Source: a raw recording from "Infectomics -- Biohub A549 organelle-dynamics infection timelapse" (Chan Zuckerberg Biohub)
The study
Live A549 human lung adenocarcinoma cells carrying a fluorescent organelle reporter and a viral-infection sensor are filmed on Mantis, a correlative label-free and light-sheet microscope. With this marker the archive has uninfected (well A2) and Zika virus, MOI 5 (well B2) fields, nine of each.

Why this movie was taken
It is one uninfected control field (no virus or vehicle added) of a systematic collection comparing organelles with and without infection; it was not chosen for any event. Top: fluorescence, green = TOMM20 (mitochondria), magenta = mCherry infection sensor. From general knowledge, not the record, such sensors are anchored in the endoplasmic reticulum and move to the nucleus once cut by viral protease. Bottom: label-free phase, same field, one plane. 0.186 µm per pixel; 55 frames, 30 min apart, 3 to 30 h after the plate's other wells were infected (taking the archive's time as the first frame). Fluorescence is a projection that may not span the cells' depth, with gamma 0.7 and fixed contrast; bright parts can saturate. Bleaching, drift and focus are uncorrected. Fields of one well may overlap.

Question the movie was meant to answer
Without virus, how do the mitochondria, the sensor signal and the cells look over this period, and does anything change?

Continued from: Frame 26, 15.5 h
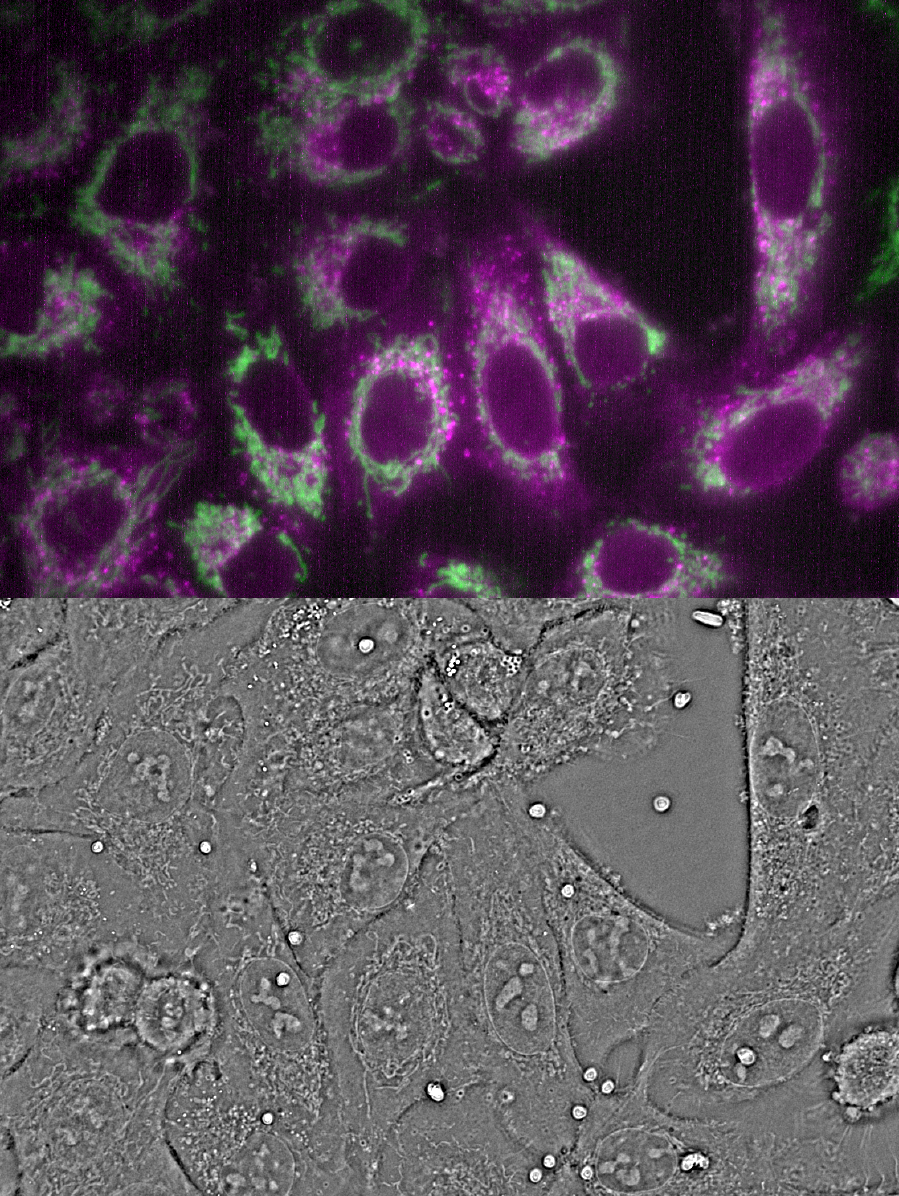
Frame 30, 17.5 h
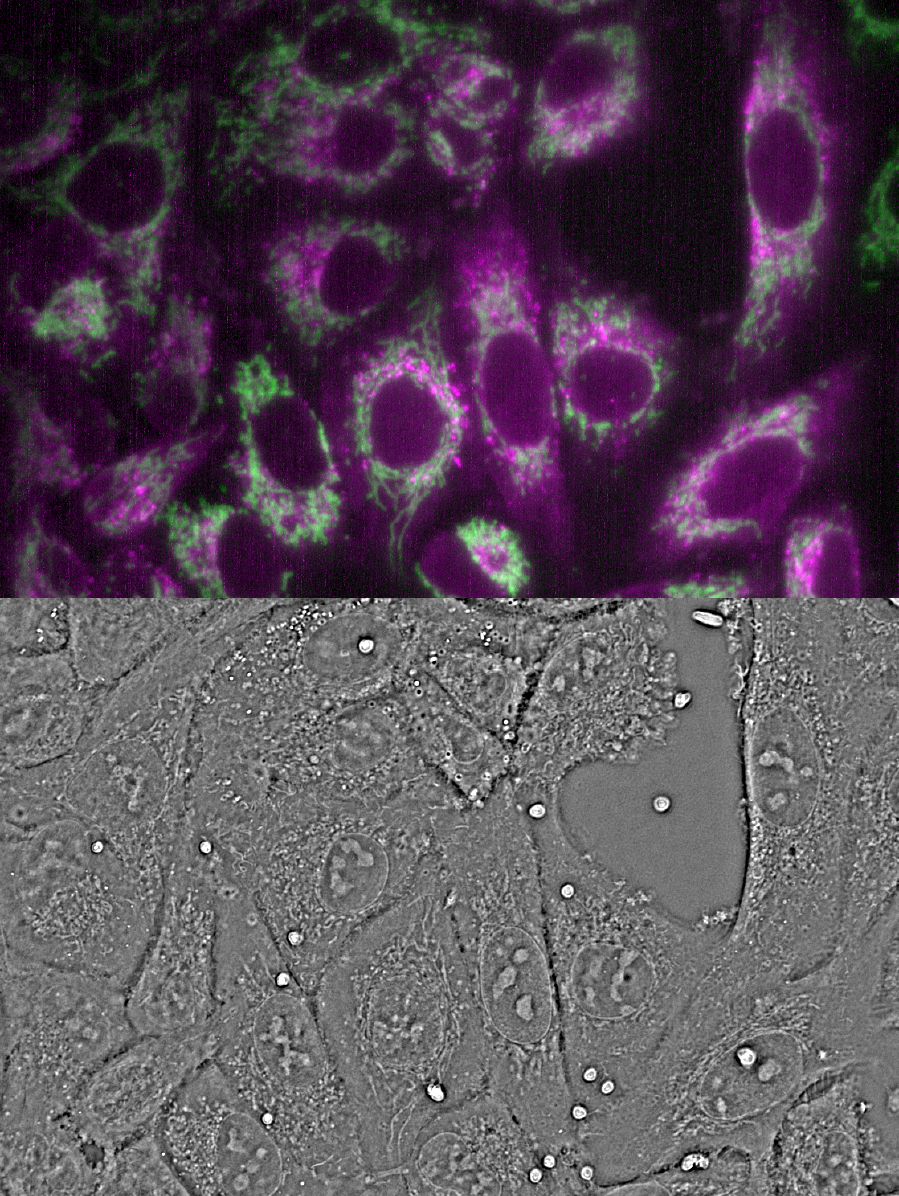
The culture keeps proliferating: a fifth cell divides, and newly divided cells rejoin the sheet at different speeds. The cell at the lower-left corner is spread at 16.0 h, a sphere by 16.5 h and two daughters by 17.0 h, which are flattening at 17.5 h. The pair just above it is already flat at 16.0 h, whereas the daughters beside the gap stay compact, perhaps because neighbours crowd them. The right-edge sphere respreads from 16.5 h with a single nucleus, and another cell rounds briefly at the lower edge. Both fit mitosis with a sister out of view, but neither division is seen.

The ring cell's upper daughter loses its taut gap edge. By 16.0 h its clump of mitochondria loosens, and they then form a ring around the nucleus as its margin bulges into the gap, probably as tension eases and lamellae extend. The gap narrows only partly.

Interphase mitochondria remain tubular, and no nucleus fills with mCherry.

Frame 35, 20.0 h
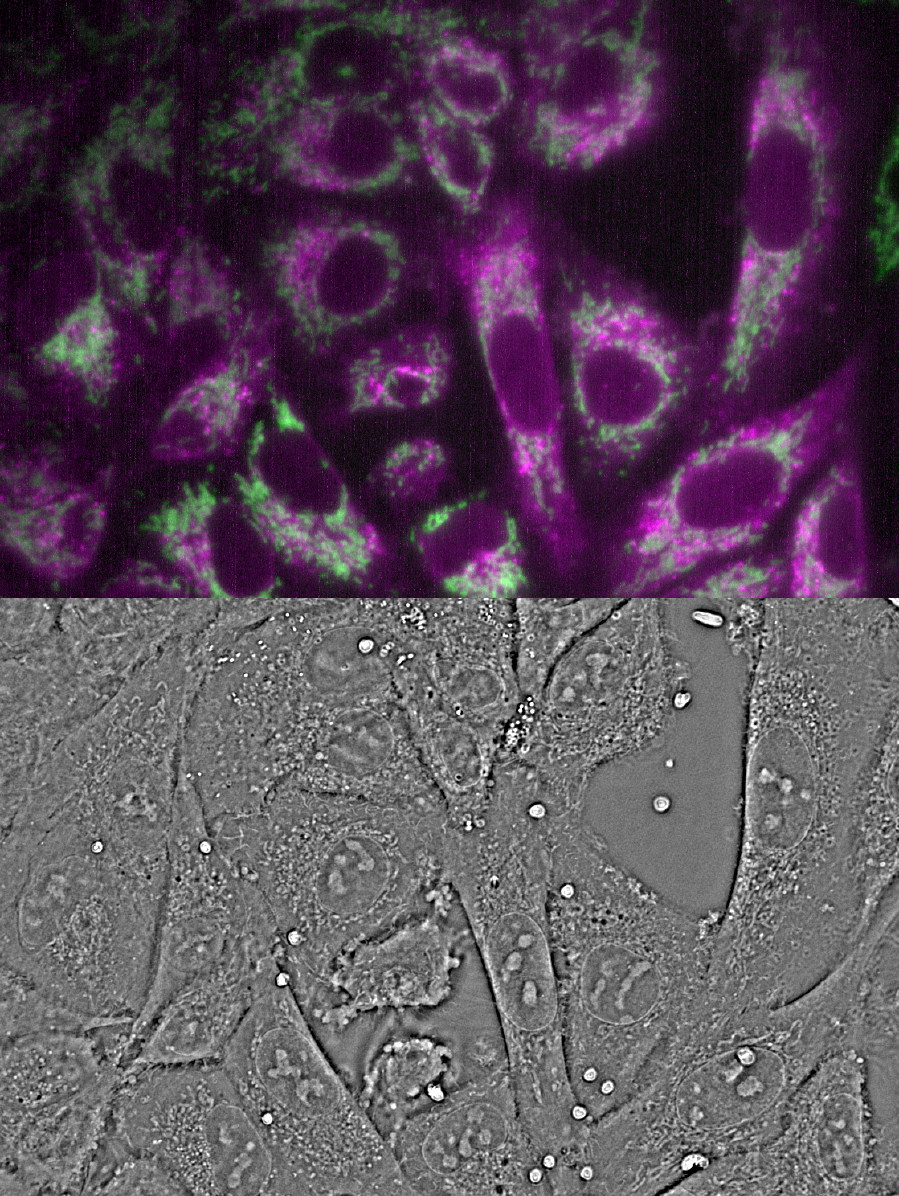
A sixth cell divides, in the lower centre, and this time mitotic entry is visible. Through 19.0 h the cell is spread, with mitochondria ringing the nucleus and long tubules reaching to its ends. By 19.5 h its margins pull in, the tubules are drawn back and the nucleus darkens relative to the cytoplasm. This is probably late prophase, with condensing chromosomes excluding the diffuse sensor, and it supports linking the ring cell's darkening to mitosis. By 20.0 h two daughters lie about 15 µm apart, ringed by blebs where the cortex probably bulges under contractile pressure, with bare substrate exposed around them. Their mitochondria are short pieces, as expected from mitotic fission. The upper daughter looks larger, perhaps because it has flattened further.

The slow daughters beside the gap finally recover: their nuclei enlarge and mitochondria form clear rings around them, so whatever slowed their spreading, perhaps crowding, did not block it. The gap narrows a little as its left margin advances. Neighbours stay tubular, and no nucleus fills with mCherry.

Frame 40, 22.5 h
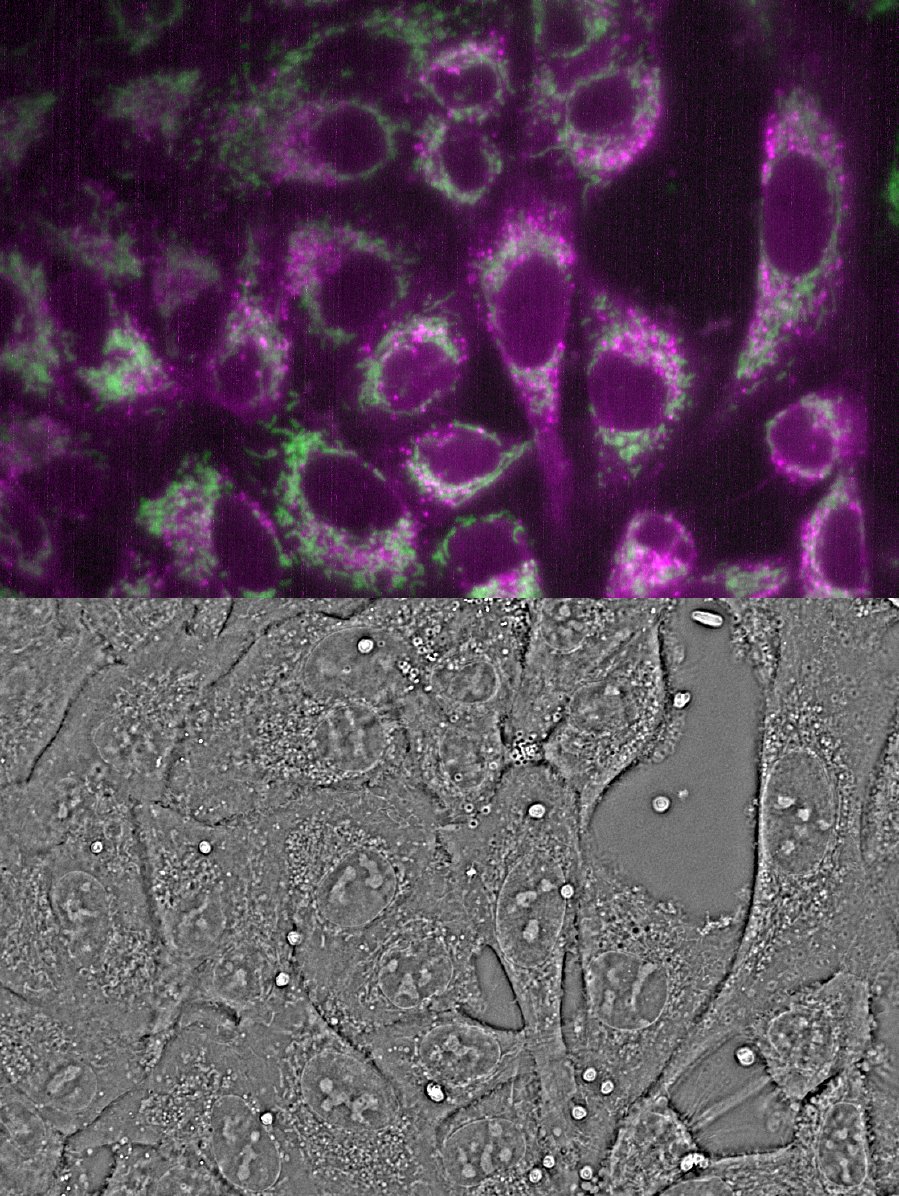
Two more cells divide, the seventh and eighth clear mitoses. The lower-right cell is still spread at 21.0 h, with mitochondria ringing a smooth nucleus. By 21.5 h it is rounded with tapered ends, and a dark centre excludes sensor and mitochondria, as aligned chromosomes would. By 22.0 h two daughters lie about 20 µm apart, and by 22.5 h about 32 µm as they flatten. Thin straight strands cross the bared substrate between them, probably an intercellular bridge plus retraction fibres. A cell at the upper left is a sphere at 21.5 h, its mitochondria a ring around a dark centre; by 22.0 h a blebbed border separates two flattening daughters, each with its own cluster of mitochondria. A third cell, cut by the top edge, is round by 21.0 h and flat by 22.0 h, so it probably divides too.

The sixth division's daughters respread quickly, leaving only a small wedge of open substrate; nucleoli return and longer mitochondrial tubules surround their nuclei, consistent with renewed fusion. The elongated central cell's nucleus shifts forward and broadens, while its tail narrows and loses most mitochondria, probably as its rear retracts. The large gap barely closes, and no nucleus fills with mCherry.

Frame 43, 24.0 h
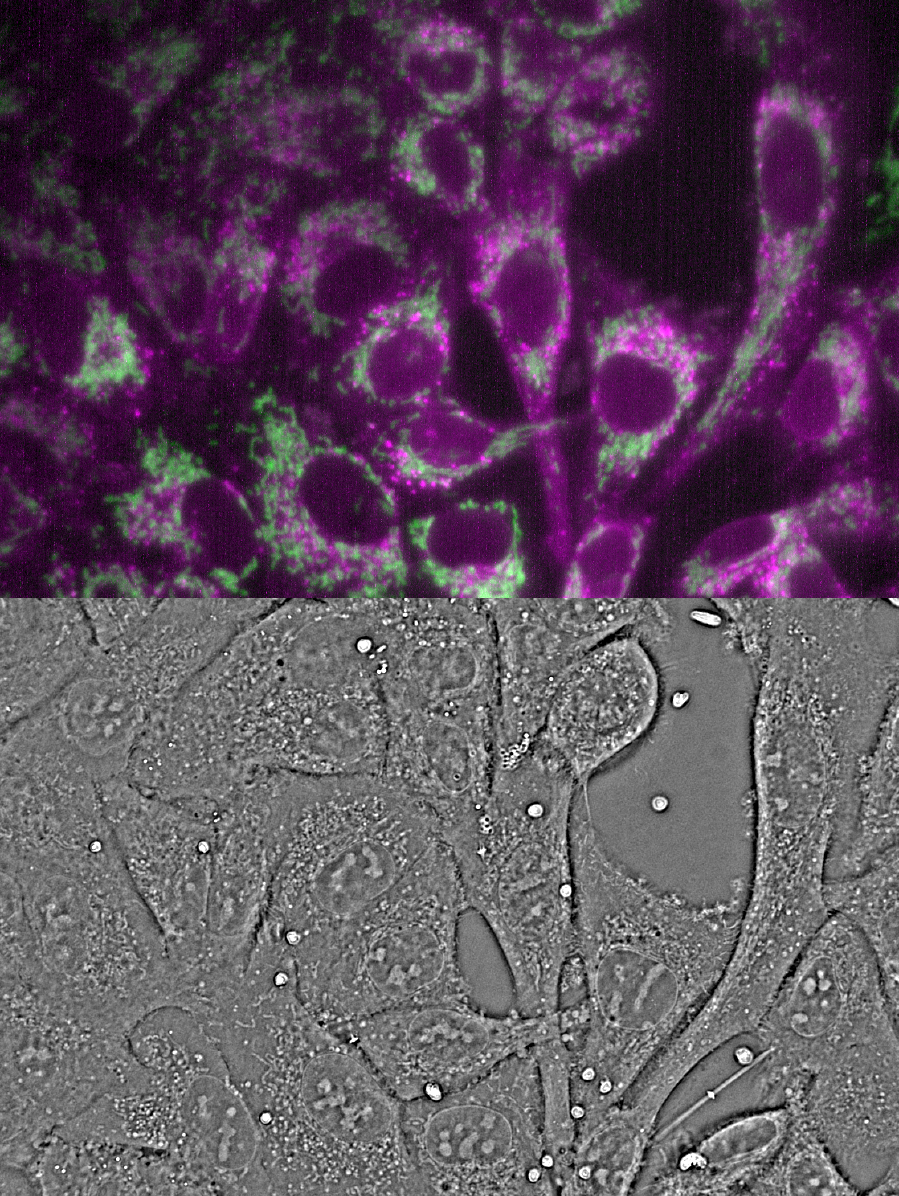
The upper cell beside the gap is probably entering mitosis, which would make a ninth division. It is still spread at 23.5 h, but by 24.0 h its margin is rounded and bright in phase, its nucleus has lost its clear outline, and short mitochondria encircle a patchy centre. A thin trailing strand marks its former edge. No separated daughters are visible yet.

The lower-right pair from the seventh division pulls farther apart, from about 32 to 48 µm between nuclei. The strands between them thin to one straight bridge with a central knob, probably the midbody, so abscission appears incomplete two hours after separation. The daughters' nuclei enlarge but are only slightly hazier than their neighbours', which does not suggest sensor cleavage.

Two cells send mitochondria into extending processes. Parallel tubules lengthen down the right-hand cell's tail, probably along bundled microtubules, while its nucleus shifts the opposite way. A lower central cell reaches across its neighbour's tail. Nucleoli blur in the right-hand cell, but its nucleus stays smooth in fluorescence, so focus or height is likelier than mitosis.

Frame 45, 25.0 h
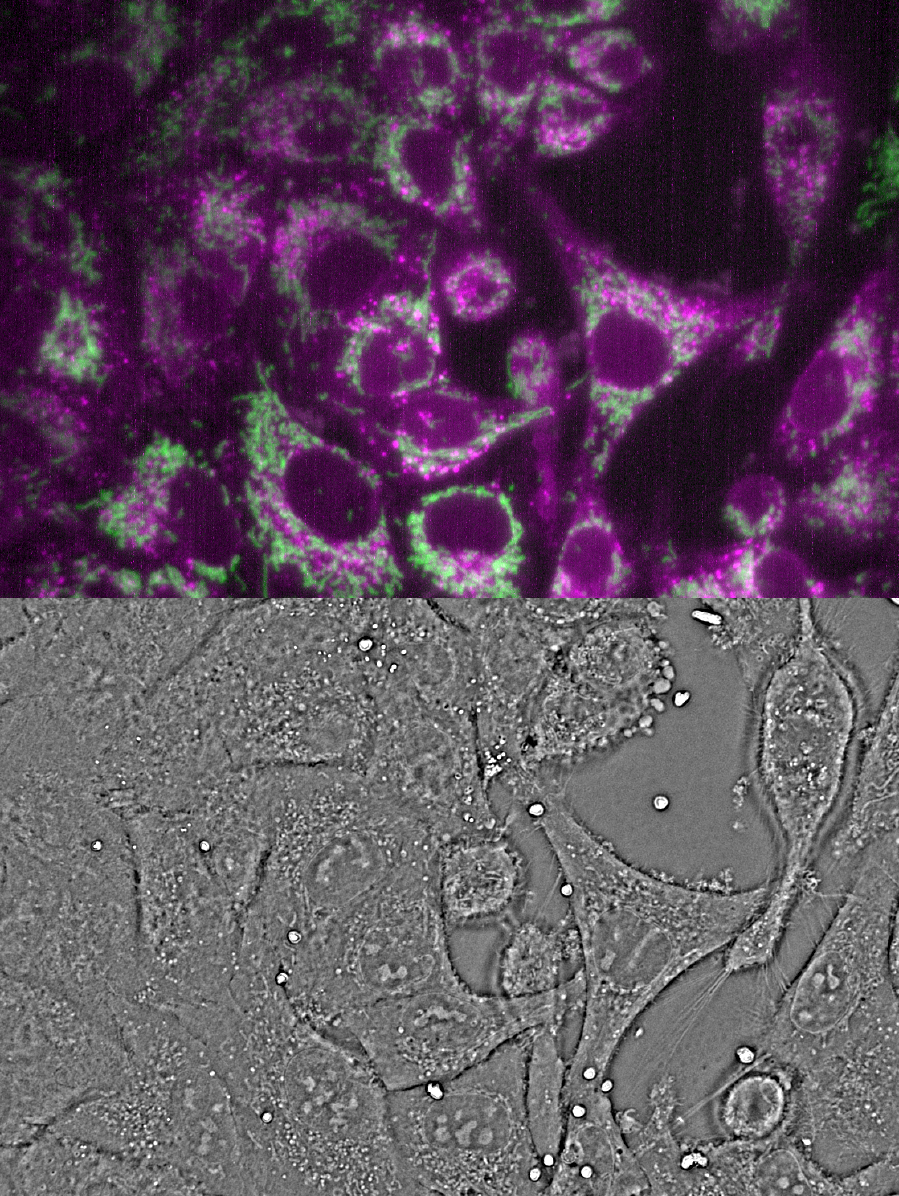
The culture goes through a cluster of mitoses. The upper cell beside the gap completes the ninth division: a cleft separates two daughters at 24.5 h, and by 25.0 h they are flattening, with blebs along the edge facing the gap. The elongated central cell makes the tenth. It is a sphere with a dark, sensor-excluding centre at 24.5 h, then two small daughters about 16 µm apart, their mitochondria packed around them. Its tail persists as a thin sensor-positive strand with few mitochondria.

The right-hand cell is probably entering mitosis too, so I would revise my focus explanation for its blurred nucleoli. It thickens, loses its smooth nuclear outline as short mitochondria appear over its centre, and withdraws its long tail, leaving retraction fibres and a mitochondrial clump near the tip. The neighbour between these cells stretches arms toward the vacated spaces, sensor-rich cytoplasm leading and mitochondria following.

A small lower-right cell also rounds but keeps a smooth nucleus, so lost adhesion is likelier than mitosis. No nucleus fills with mCherry.

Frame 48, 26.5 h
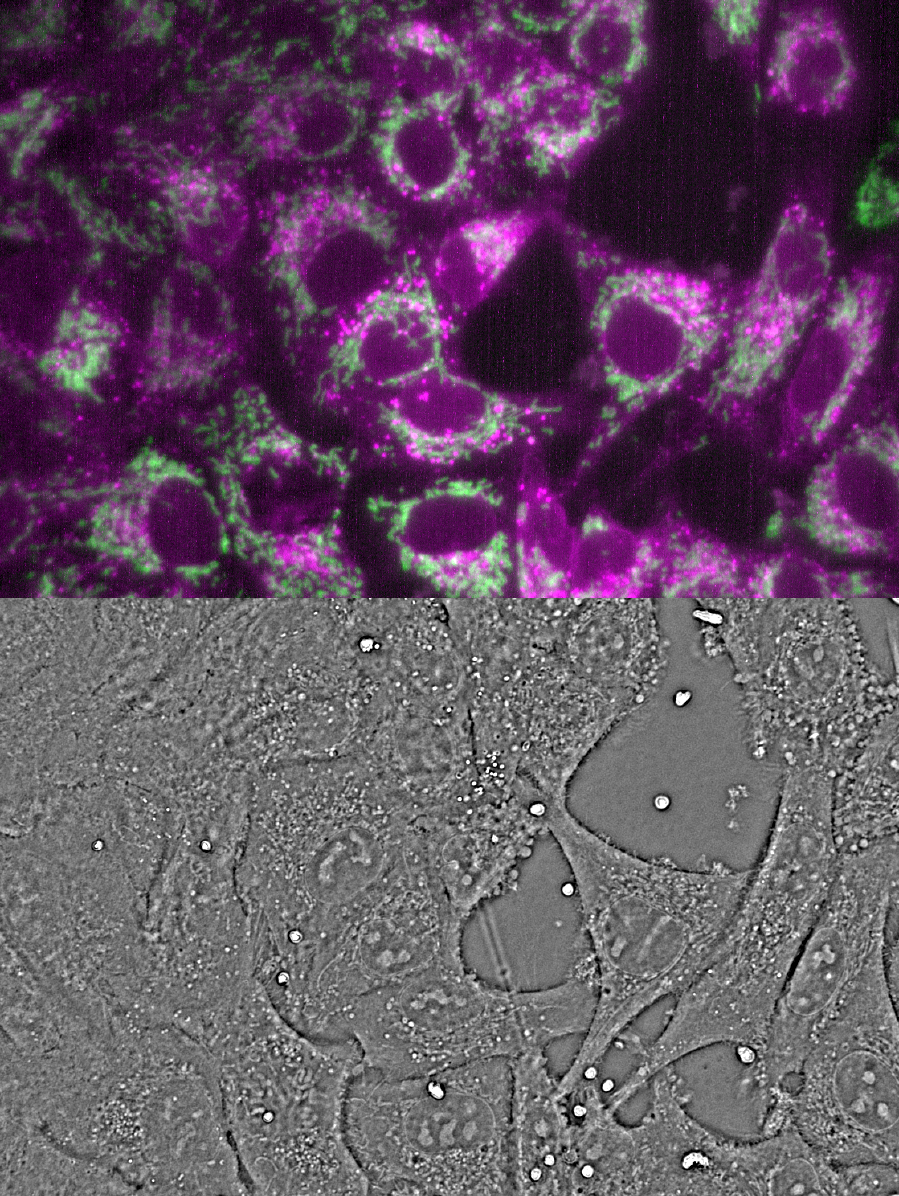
The right-hand cell divides, the eleventh clear mitosis: two daughters joined by a narrow neck appear at 25.5 h and are flattening by 26.0 h. The lower daughter stretches along the parent's former tail, its mitochondria below its nucleus and a broad lamella entering the lower gap. The tenth division's daughters separate from 16 to about 40 µm within half an hour as the lower one moves into its parent's old tail. In both divisions, retained adhesions probably guide respreading; in other cells, daughters respread along retraction fibres into their mother's footprint (PMC7614879). Straight strands still cross the bared substrate between the tenth pair, perhaps an unsevered bridge.

The ninth division's daughters lose most blebs and regain mitochondrial rings as cortical pressure presumably eases.

A large lower-left cell may be entering mitosis: by 26.5 h it narrows, its smooth nucleus becomes an irregular, sensor-poor area, and its mitochondria are shorter. The small round lower-right cell is no longer distinguishable; detachment and respreading both remain possible. No nucleus fills with mCherry.

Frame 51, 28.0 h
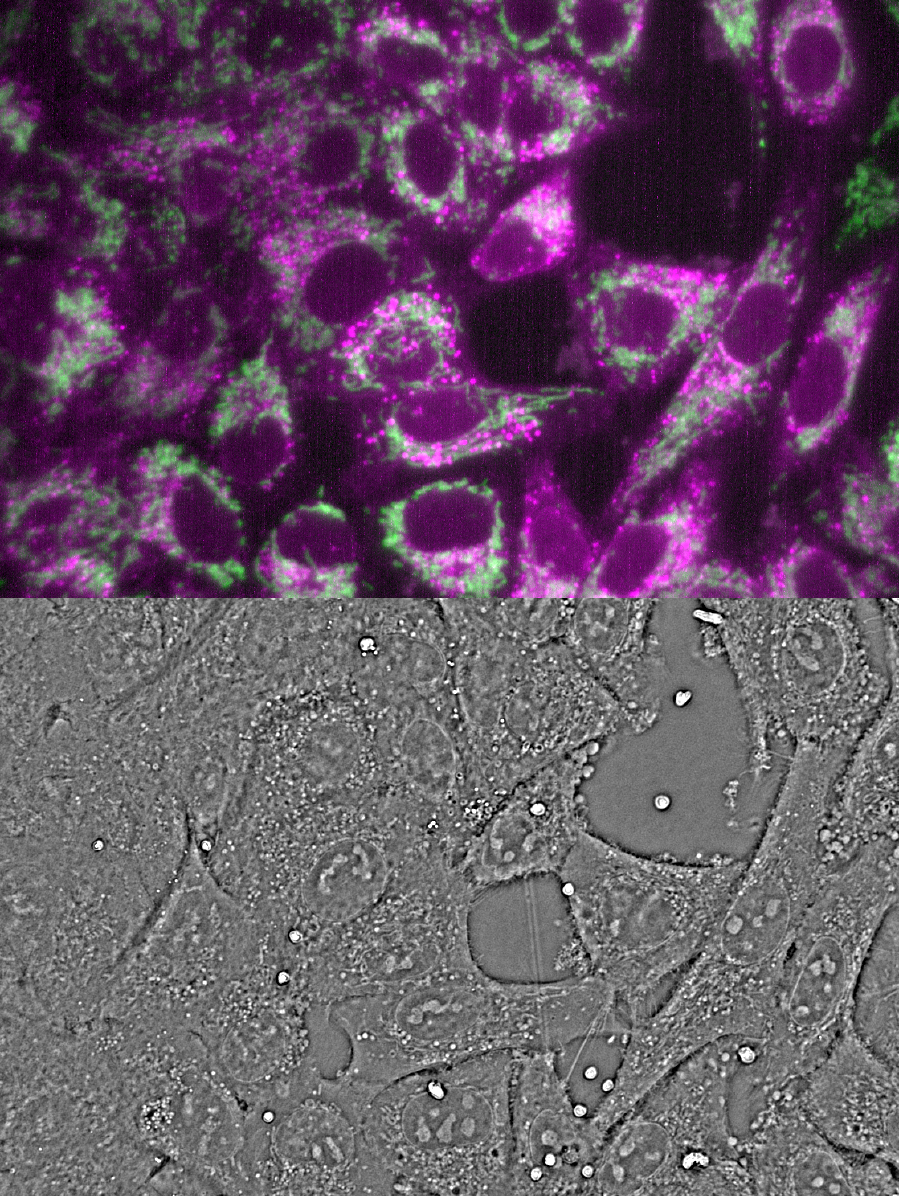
The large lower-left cell divides, the twelfth clear mitosis, confirming the entry suspected at 26.5 h. By 27.0 h it has become two rounded daughters about 18 µm apart, with mitochondrial fragments scattered through both and bare substrate beside them. By 28.0 h they are flat, with clear nuclei. Their mitochondria first wrap the nuclei at 27.5 h, then gather mostly on the sides facing away from the sister, probably as interphase microtubules reform around each centrosome.

The tenth pair probably remains tethered three hours after dividing. The straight strands between them swing toward vertical as the upper daughter moves about 9 µm sideways, as an attached bridge would. That daughter also fills the pointed end of the smaller gap.

The spindle-shaped right-hand cell advances into the lower gap: parallel mitochondria fill its process and the nucleus follows by roughly 12 µm. Mitochondria newly overlap its left neighbour's nucleus, but that cell stays spread, so mitotic entry is uncertain. No nucleus fills with mCherry.

